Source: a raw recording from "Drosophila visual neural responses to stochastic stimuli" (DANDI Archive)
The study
The authors image neurons of the motion-detection circuit in the optic lobe of living flies during visual stimulation. They alter ion channel expression in single cell types to ask how the timing of inputs to the direction-selective T4 (light-edge) and T5 (dark-edge) cells affects speed tuning.

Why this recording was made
It is one of many, and by its label a genetic control: Mi1 driver, no manipulation; female. T4 and T5 carry GCaMP6f (brighter when calcium rises), imaged by two-photon at 930 nm. Left: fluorescence, fixed contrast. Right: dF/F against each pixel's 25th percentile in this clip, so mid-dark grey is no change and white a rise. Each frame averages 4 raw frames, about 0.31 s; the clip is the first 59.69 s of a longer recording, timed at the stated 13 Hz (the series header says 3 Hz, taken as an error). Scale and orientation are unknown. Frames appear already motion-corrected: black margins, edge lines and jumps can be artefacts, and 63 raw frames were shifted back. Stripes or uniform flicker are probably stray stimulus light. The session included sine-wave gratings, but what was shown during this clip is not stored.

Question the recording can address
Do T4 and T5 signals change during this minute, and if so where and when?

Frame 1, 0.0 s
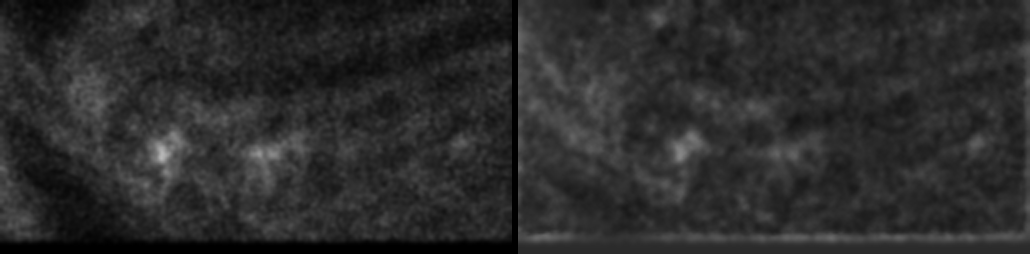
T4 and T5 cells are the first strongly direction-selective neurons in the fly's motion pathway. From other work, T4 dendrites in the medulla combine inputs with different time courses: fast excitation from Mi1 and Tm3, flanked by slower inputs such as Mi9, Mi4 and CT1. T5 does the equivalent for dark edges in the lobula, using Tm cells. Each cell therefore responds best to one direction over a range of speeds, and both types send axons to the lobula plate, where four layers separate the four directions. The study alters channels in single cell types to shift that timing. Here Mi1 is unmanipulated, so these responses serve as a normal reference.

At the start, calcium is raised in only a few places. Two compact patches of labelled neurites are brightest, and both also stand above their own baselines in dF/F, the first more strongly, so they are probably active and not just densely labelled. A fainter spot farther along the same band is also slightly raised, while the tissue between, including the close-up, stays near baseline. The patches are probably clusters of terminals or dendrites, but one frame cannot identify the neuropil, separate T4 from T5, or tell spontaneous from visually driven activity.

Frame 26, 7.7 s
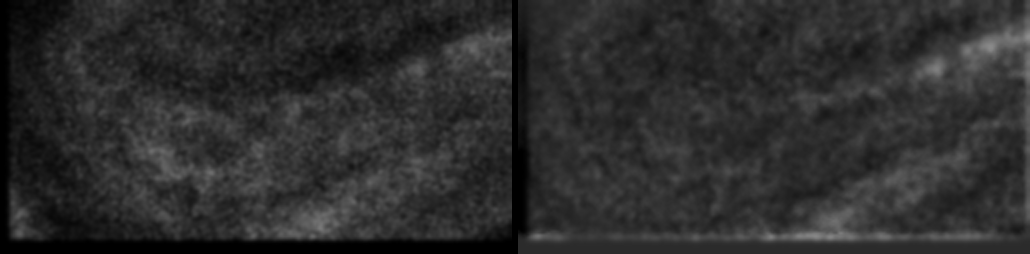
The raised calcium signal does not stay in one place. Labelled neurites in the two bright patches lose most of their excess within about a second, but the first patch flares again at 3.1 s, more strongly than at the start, before fading. The small spot farther along the band is gone by about 4 s. Repeated brief rises in one place suit GCaMP6f following short calcium events, although tissue moving in depth could also hide and reveal a patch. The ring of small bright points beside it at 5.2 s has only a weak dF/F rise, so it is probably mostly resting label.

A different group then becomes active. Neurites at the outer upper end of the neuropil rise from about 5.8 s. By 7.7 s they form a strip along the border of the dark zone, with a second, roughly parallel strip below and tissue between them near baseline. The upper strip, which contains brighter clumps, could be T4/T5 terminals or dendrites responding together within one layer. This frame was shifted, but the rise began nearly 2 s earlier and the resting landmarks have moved only slightly, so displacement alone is an unlikely cause.

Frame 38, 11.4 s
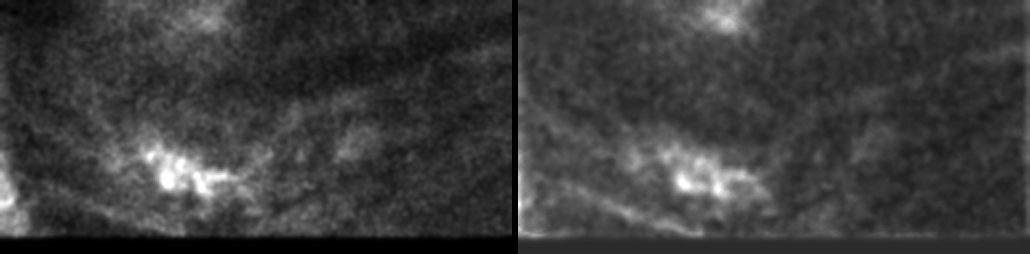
A cluster of T4/T5 neurites has taken up calcium together, and the activity is probably already moving. The rise starts at 11.1 s in neurites that were near baseline at 10.8 s and reaches about 430% dF/F. At 11.4 s those first neurites have fallen to about 290%, while several bright, partly merged points just farther along the band are strong. The points could be neighbouring dendrites or terminals. GCaMP6f can follow changes this fast, and most surrounding tissue does not brighten with them. From other work, T4 and T5 have small receptive fields laid out retinotopically, so a local stimulus could drive such a group. Without the stimulus record, this is a guess.

A separate patch at the upper border follows a different time course: it appears by about 9.2 s, reaches a plateau near 9.8 s and holds it through 11.4 s, although its outline narrows. This difference in timing favours local activity over uniform stray light.

The two strips were still raised at 8.3 s despite changed frame alignment, so the shift at 7.7 s alone does not explain them. The upper one had largely faded by 9.5 s, while the lower one lingered weakly.

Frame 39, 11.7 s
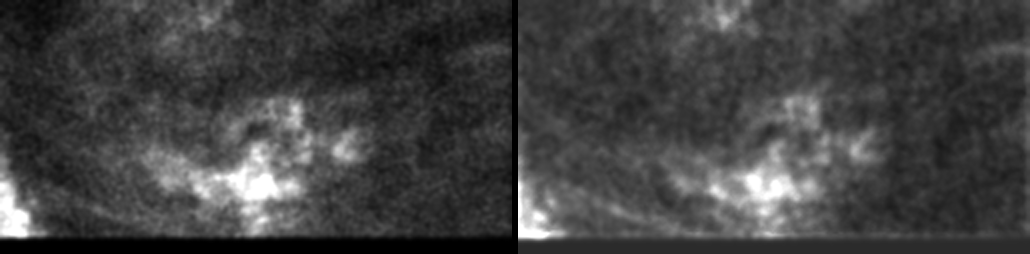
The calcium signal has passed from one group of T4/T5 neurites to their neighbours along the same band. The neurites that led at 11.1 s still show as a weaker tail, at little more than a third of their peak, while the adjoining neurites, weak or near baseline at 11.4 s, now exceed 450% dF/F. An irregular arc above them also rises, and a small patch beyond, faint before, brightens. A sideways shift of the whole image cannot explain this, because the patch at the upper border stays in place and only dims.

In the retinotopic map, a moving edge or grating bar would excite neighbouring columns in turn, so this order fits a travelling stimulus. The decline of the first group over about 0.6 s is plausible for GCaMP6f. Tissue tilting through the focal plane is a weaker alternative, because the resting structure of the band keeps its place and pattern. A rise at the opposite edge also strengthens, so the change is not confined to one group.

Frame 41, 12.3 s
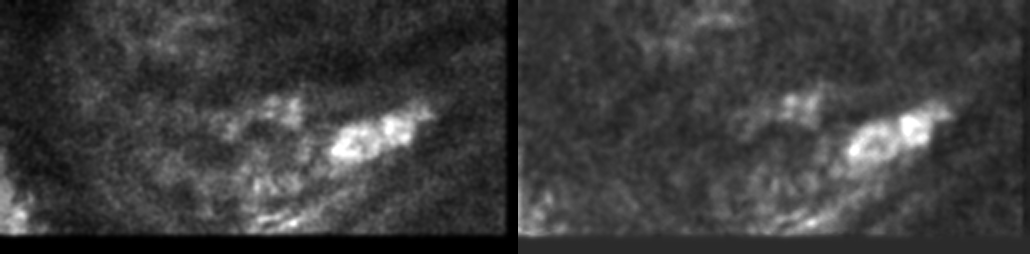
The raised calcium signal has moved farther along the band of T4/T5 neurites in the same direction. The small patch that was only slightly raised at 11.7 s becomes strongest at 12.0 s. By 12.3 s its neighbour farther out has joined it, while the group that led at 11.7 s has fallen to weak points. Counted from the first neurites at 11.1 s, this is a consistent sequence lasting about 1.2 s, which strengthens the idea of a stimulus edge or grating bar crossing neighbouring columns of the retinotopic map. Fading over two averaged frames is also plausible for GCaMP6f.

Focus is a lesser concern than it looks. The 12.0 s frame is blurred and the thin lines seen at 11.4 s return sharply at 12.3 s, but this blur has come and gone about every 0.8 s since the start, while the activity advances steadily through sharp and blurred frames alike. The arc above fades and returns in the same place, probably because of that blur. The first active patch of this frame now forms a ring with a dimmer centre, perhaps neurites around unlabelled tissue or a cell body; scale is unknown.

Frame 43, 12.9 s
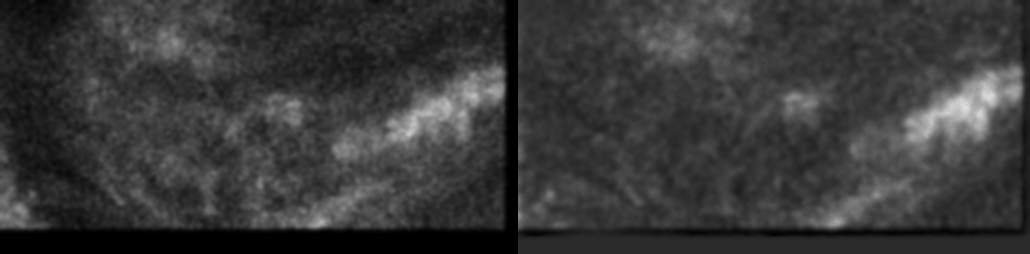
The calcium signal keeps moving outward through the band of T4/T5 neurites and now reaches the edge of the field. The ring-shaped group falls sharply by 12.6 s, while its outer neighbour stays strong and sprouts a raised extension. By 12.9 s the outer neurites, near baseline at 12.3 s, form a long active stretch, and the neighbour is dimming behind them. The sequence has held one direction for about 1.8 s and crossed most of the band, which fits a stimulus edge crossing successive columns of the retinotopic map. The short, repeated branches on the inner side of the stretch may be neighbouring columns' neurites, but this is a guess.

The central patch weakens but stays in place, so a whole-field sideways shift cannot explain the advance. Movement in depth is also an unlikely cause: the regular blur does not follow the advance, and another Mi1 control fly of this dataset shows a sweep with the same order at nearly the same time after its recording begins. That points to a shared stimulus schedule, though no stimulus log is stored. The outer limit of the response is now out of view.

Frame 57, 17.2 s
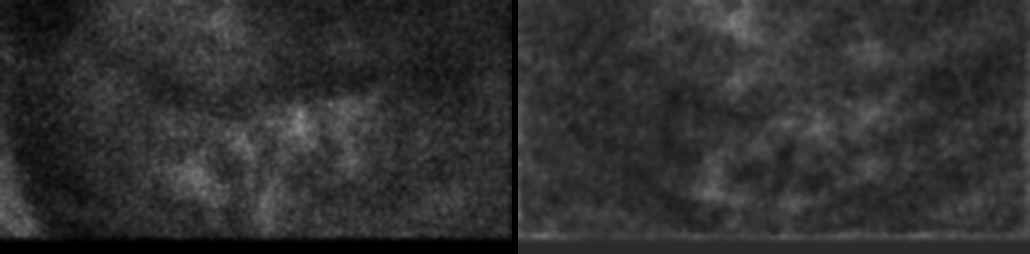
The travelling calcium response has ended. By 13.5 s the T4/T5 neurites in the outer stretch are back near baseline except for a remnant at the field edge, and by 14.5 s that has gone too. The outward order therefore holds to the end, as expected if a stimulus edge left these columns' receptive fields, and the decay is plausible for GCaMP6f. No second sweep crosses this band by 17.2 s, so a rapidly repeating grating is not evident. The resting structure of the band still shows its usual pattern, so loss of focus is an unlikely reason for the silence.

Most of the tissue is quiet around 15.1 s, although the central patch never fully returns to baseline. At 16.0–16.3 s neurites there join their neighbours in a narrow raised row just below the dark zone, with a separate spot beneath it, and the row is clear again at 16.9 s. Its diffuse look at 16.6 and 17.2 s comes from the recurring blur and is not a decay. A separate patch at the upper border dips around 15.4 s and recovers by 16.0 s. These are probably local, more sustained responses of other T4/T5 neurites.

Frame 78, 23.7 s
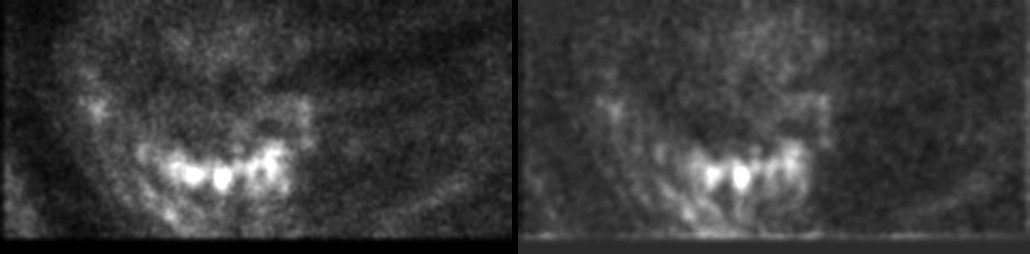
T4/T5 neurites now show one of the strongest calcium rises so far, and it is already travelling. At 23.1 s a curved strip near the inner margin of the tissue and the mid-band row are brightest. At 23.4 s a compact cluster beside the strip leads, and by 23.7 s a curved row of clumps farther along, near baseline at 22.8 s, is intensely raised in both fluorescence and dF/F. The clumps are roughly evenly spaced, so they may be terminals or dendrites of neighbouring columns. The order runs the same way as the sweep of 11.1–13.2 s and starts about 12 s after it, as if another stimulus edge were crossing these columns. A small dark hollow just above the row keeps nearly the same place from 18.5 s, so sideways displacement cannot easily explain the rise.

Before this, a narrow row of neurites just below the dark zone stood out at 18.5 and 19.4 s along its whole length, then shrank to a remnant by 20.3 s; most tissue was quiet at 21.5 s. A patch near the upper border rose at 22.2 s, broadened at 22.8 s and weakened by 23.7 s. Different neurite groups are thus recruited in turn, but no stimulus record ties them to a grating.

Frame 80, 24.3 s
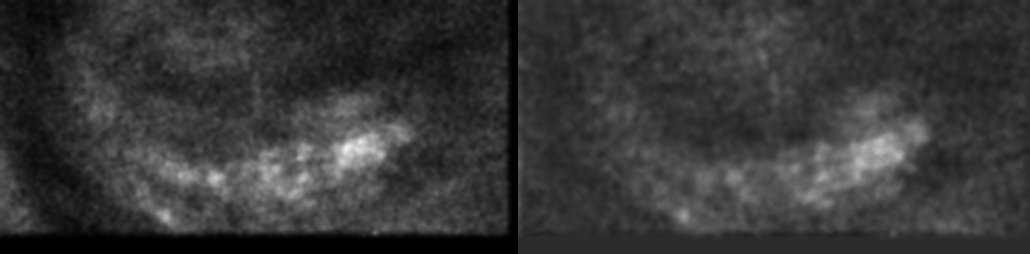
The calcium rise is passing along the band of T4/T5 neurites as a second outward sweep. By 24.0 s the first clumps of the row have dimmed while their neighbours on the outer side stay strong and a thin, hooked process lights up. Tissue farther out, near baseline at 23.7 s, begins to rise, and by 24.3 s it is the strongest part of the band.

One clump stays in place as it fades, so sideways displacement cannot explain the advance. The order again fits a stimulus edge exciting neighbouring retinotopic columns in turn. The activity crosses the middle of the band almost exactly 12 s after the first sweep did, and it follows much the same path, so the same columns are probably being driven again. Two events alone do not establish a repeating stimulus.

Movement in depth is a weak rival. The hooked process loses its sharp outline at 24.3 s, but this blur recurs regularly, and the active stretch keeps advancing through it. The stretch is broader and dimmer than the 23.7 s peak, partly for that reason.

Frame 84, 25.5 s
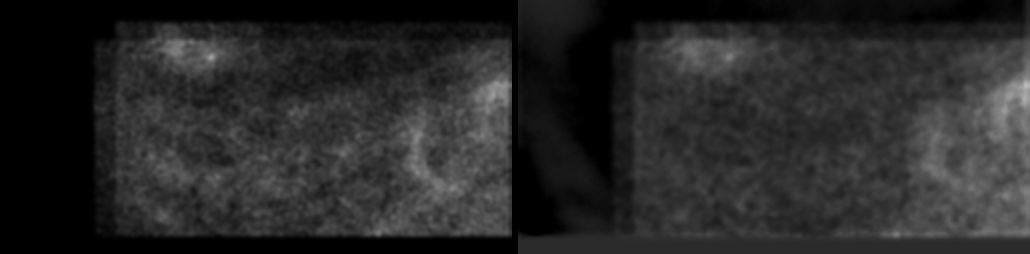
The second calcium sweep runs outward through the T4/T5 band and reaches the field edge, as the first did. At 24.6 s the signal concentrates in a compact clump at the band's outer tip, with a weaker parallel strand beside it, while the neurites behind dim. By 25.2 s that clump has given way to a curved group around a dark hollow, and tissue beyond rises. At 25.5 s the curved group is fading in place and the outermost neurites are strongest. Repeating this order about 12 s after the first sweep strengthens the case for a recurring stimulus edge crossing retinotopic columns. Another Mi1 control fly shows both sweeps, in the same order and at nearly the same times, so the timing is set by something shared between recordings, probably the stimulus.

Wide margins mark a large alignment correction from 25.2 s, but the resting landmarks keep their place, so the tissue itself has not moved across the field. The original row loses its distinct clumps mainly because its calcium has fallen. The hollow stays aligned too. A patch near the upper border starts to rise at about 25.2 s and is stronger at 25.5 s.

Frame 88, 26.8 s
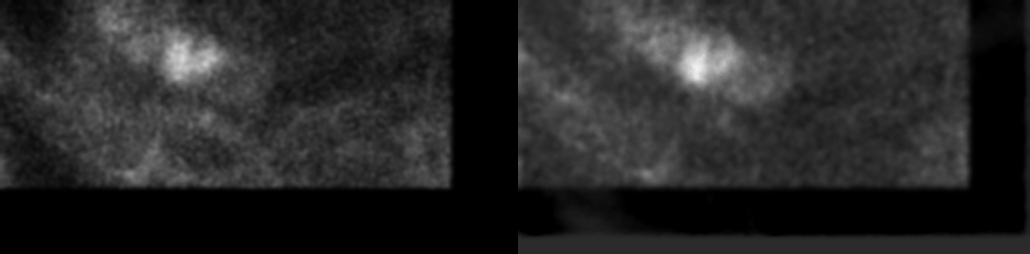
The second sweep ends while a different group of T4/T5 neurites becomes active. Calcium in the outermost neurites falls from a clear peak at 25.5 s to a diffuse glow by 25.8 s, and only weak strands around the hollow remain at 26.2–26.5 s. By 26.8 s much of that outer region has left the field, so its final decay cannot be followed.

Meanwhile, neurites in the patch near the upper border brighten in fluorescence and dF/F. By 26.2 s they form a strong cluster, at 26.5 s lobes separated by dark gaps, and at 26.8 s a bright clump with a raised tail on one side. They keep nearly the same place across a large alignment change, and their rise began before it, so local activity is more likely than a pure shift artefact. This patch may serve another part of visual space or another layer, but that is a guess. Sharpness varies between frames, so depth movement probably shapes the lobes, and the tail may simply have entered view.

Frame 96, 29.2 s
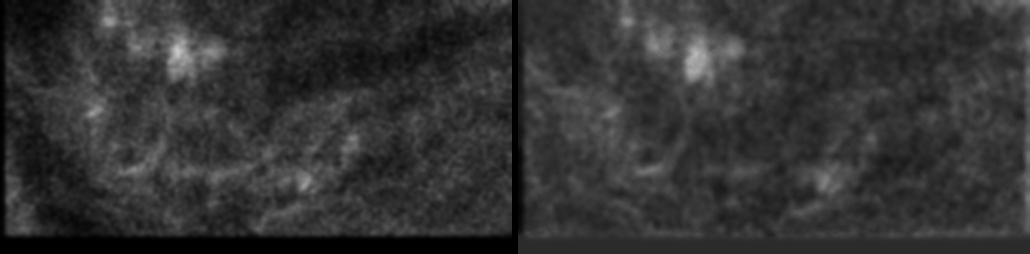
The upper-border T4/T5 neurites reach their peak calcium and then relax slowly without passing activity to neighbours. Their cluster splits into two lobes at 27.1 s, one lobe becomes intensely raised in both fluorescence and dF/F at 27.7 s, and it then weakens through 28.3 and 28.9 s. At 29.2 s it remains moderately raised, with smaller clumps on either side. Being raised for more than 3 s outlasts a single brief GCaMP6f transient, so input to these cells probably continued or repeated, unlike in the sweeps, where each group faded within about a second. The stretched shape at 28.0 s is probably not spread, because that frame mixes two alignments.

A separate small group nearer the opposite border rises at 28.9 s and persists at 29.2 s, joined by a weak strand. It could be new local activity, but the hooked process blurs at 28.0 and 28.9 s and sharpens at 29.2 s, so depth movement continues and may have brought it into focus.

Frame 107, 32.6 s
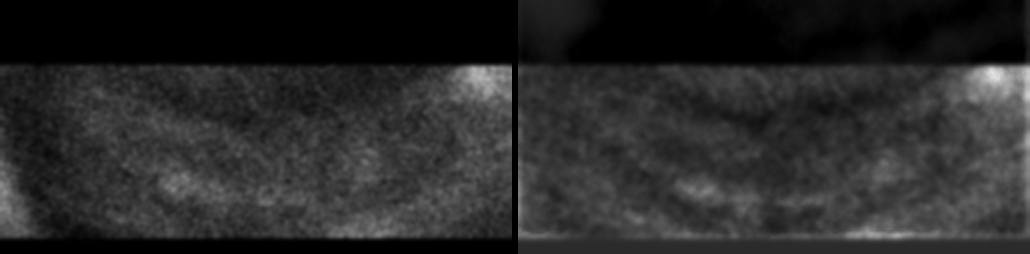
The upper-border T4/T5 neurites return towards baseline as activity appears elsewhere: their cluster is weak by 29.8 s and almost gone by 30.5 s, ending the sustained rise. Meanwhile the small group nearer the opposite border fades, and neurites farther out along the band rise at 29.8 s, then disappear by 30.5 s. This resembles one step of the earlier sweeps, but it is weak and isolated, so I would not call it a third sweep.

Calcium next rises in neurites at the outer upper corner, faintly from 30.8 s, more clearly at 31.4 s, and across a broad area at 32.0 s. The build-up over more than a second, before the large alignment change, suggests local input to these cells. The strong peak at 32.6 s is also probably activity: the resting landmarks in that frame are somewhat displaced, but the corner is about three times as bright as the brightest resting structure near it, which a misplacement could not supply. Clumps near the lower border at 32.0 s are brief, and the line there at 32.6 s lies along the corrected edge, so neither is firm evidence of activity.

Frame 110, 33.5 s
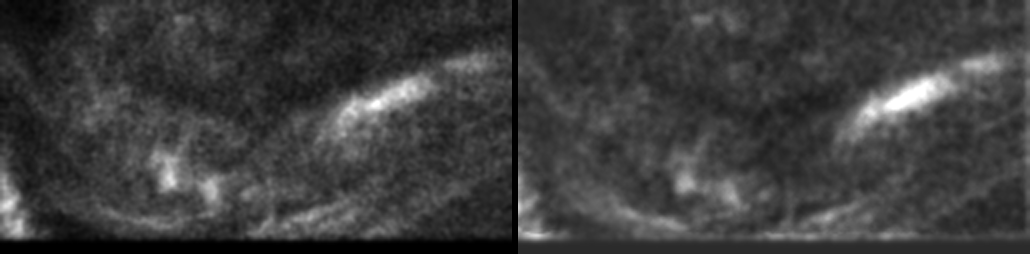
A calcium rise is now moving inward through T4/T5 neurites, starting from the outer corner. The corner neurites are still strong at 32.9 s under a different alignment and form two tiers of clumps. By 33.2 s the rise is dimmer and reaches farther inward, and by 33.5 s the inner neurites form an intense narrow streak, leaving a weaker segment behind.

The clumps near the opposite border hold nearly the same place from 32.9 s, so a sideways shift cannot explain the advance. The order fits a stimulus edge crossing retinotopic columns, but it runs opposite to the two earlier sweeps. It also takes a different path: the streak hugs the upper margin of the band, where the outward sweeps ran clearly deeper at the same positions along it. From other work, T4 and T5 axons sort by preferred direction into four lobula plate layers, and the first two hold opposite horizontal directions [PMC5582866]. These neurites therefore probably belong to a neighbouring layer tuned to the opposite direction, although the neuropil is not identified here. Fine strands and those clumps sharpen at 33.5 s, so the return of good focus probably adds to the streak's narrowness.

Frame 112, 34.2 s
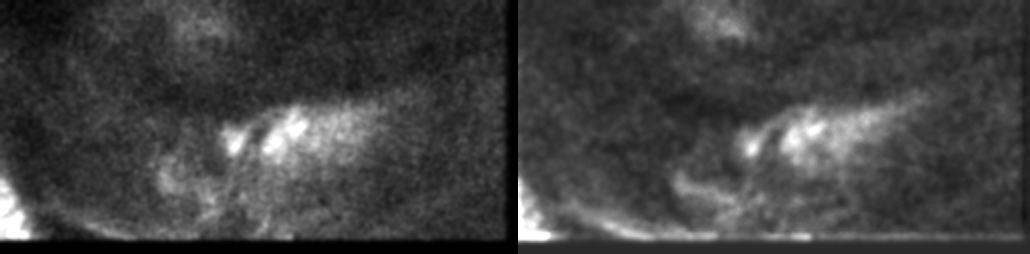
The calcium rise keeps travelling inward through the band of T4/T5 neurites and has now reached tissue well beyond the 33.5 s streak. At 33.8 s the strongest dF/F lies just inward of the earlier peak, and a short branch rises below it. By 34.2 s two bright clumps farther in, separated by a dark gap and joined by a thin arc, lead the response. The outer neurites have almost returned to baseline, while those between form a weaker, diffuse tail, plausible for GCaMP6f decay. The sweep has now kept one direction for about 2 s, strengthening the case for a stimulus edge exciting neighbouring retinotopic columns in turn.

The clumps near the opposite border dim almost in place, so sideways displacement cannot explain the advance. Refocusing may still contribute, because the streak broadens into clumps and fine strands blur. A separate patch at the upper border rises at 33.8 s and persists, probably local activity. The bright lower corner touches the corrected edge, so it is weak evidence.

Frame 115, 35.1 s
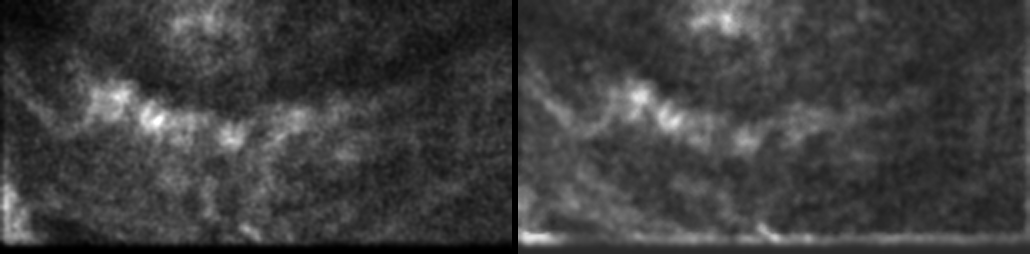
The calcium rise passes the middle of the T4/T5 band and keeps going in the same direction. At 34.5 s the inner of the two clumps peaks intensely while neurites just beyond it start to rise. By 34.8 s these neighbours lead, and by 35.1 s the strongest dF/F lies in two clumps farther along. The 34.5 s clump fades in place, and the patch at the upper border holds its position, so sideways displacement cannot explain the advance.

The active zone follows the band's curve, dipping and then climbing again, as expected if a stimulus edge excites successive retinotopic columns within one curved layer. The sweep has lasted nearly 3 s, and each group falls from its peak within roughly 0.3–0.6 s, leaving a weak trail.

The lower response after 34.5 s may be partly optical, since 34.8 s is blurred. A thin strand beyond the leading clumps sharpens at 35.1 s and may simply have come into focus. The upper-border patch has stayed raised since 33.8 s, so its activity is more sustained and not part of the sweep.

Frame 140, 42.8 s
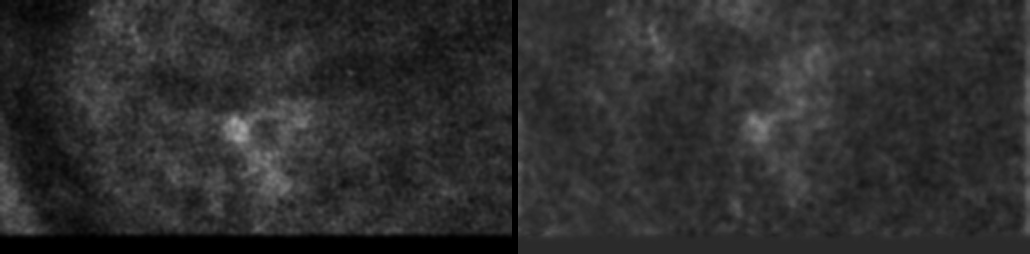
The reverse sweep ends, and the T4/T5 neurites fall into a quieter period broken by one strong local calcium rise. The leading clumps fade near the inner end of the band by about 35.4–35.7 s. By 36.3 s the band is quiet except for a diffuse glow at the upper border and a modest curved row in mid-band, which is clearest in the sharp frames between 36.0 and 37.2 s. Weak patches appear along a diagonal at 37.5 and 38.8 s, without a clear order.

At 40.3–40.6 s the same curved row rises strongly in fluorescence and dF/F. It has the place and shape of the row that stood out at 16–19.4 s, so these neurites have responded again about 24 s later, without a travelling edge around them. It is much weaker by 41.5 s, when a separate patch above and neurites below are raised. By 42.8 s a small clump with faint branches remains. These cells may have receptive fields or direction preferences unlike those in the sweeps, but that is a guess.

No outward sweep followed about 12 s after the second one; the inward sweep came instead, about 10 s after it at mid-band. If a stimulus edge recurs, it therefore probably changed direction.

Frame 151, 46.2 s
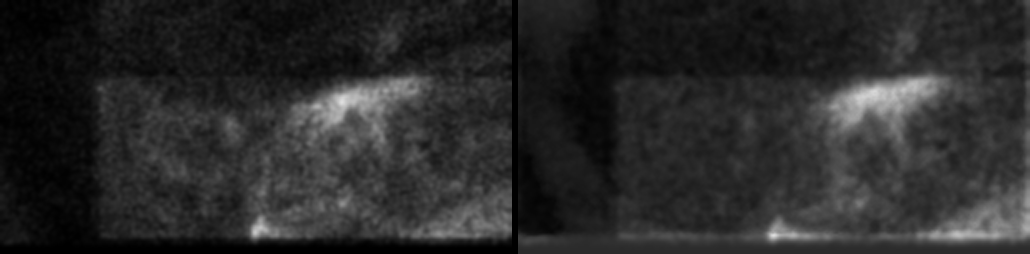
A new inward calcium rise is starting in the T4/T5 neurites, from the same outer side as the 32–35 s sweep and about 12 s after it. The mid-band clump and its branches stay modestly raised until 44.3 s, then fade slowly, so those cells are not driving this event. Neurites at the outer edge brighten from 44.6 s and clearly at 44.9 s, before the large alignment change. By 45.5 s the rise reaches inward, with a beaded process below it, and by 46.2 s an intense streak lies farther in, again along the upper margin of the band and above the path of the outward sweeps.

The old mid-band clump remains faintly visible in nearly the same place, and the resting landmarks that can still be seen show no net shift, so the alignment correction does not mark tissue sliding across the field. A return in the same direction, through the same narrow path, after the same interval as the two outward sweeps supports a recurring stimulus edge. The streak's upper limit meets an alignment edge, making its shape and the outer dimming uncertain. The bright lower spots touch the corrected border and are weak evidence.

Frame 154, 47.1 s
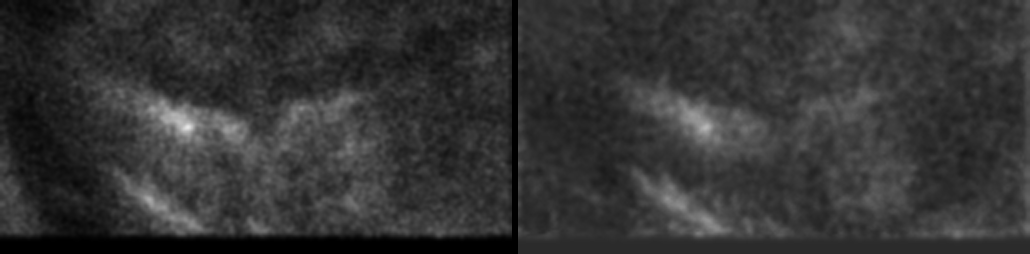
The inward calcium rise has crossed the middle of the T4/T5 band and now occupies its far side, so the event beginning at 44.9 s is probably a second inward sweep. The intense streak weakens by 46.5 s as neurites across a narrow notch start to rise. At 46.8 s these neurites form two bright clumps, and by 47.1 s they lead, with a tail extending farther along while the outer arm fades almost to baseline. From 46.8 s the outer arm keeps nearly the same place as it dims, so sideways misalignment cannot explain this handover, although the 46.5 s frame is blurred and the large alignment correction ends around it.

A second strip, roughly parallel to the leading arm, emerges at 46.8 s and strengthens with it. It could be another T4/T5 layer or neuropil viewing the same part of visual space, perhaps the paired strips seen at 7.7 s. Joint activation would suit a shared stimulus edge, but depth movement may also have exposed both.

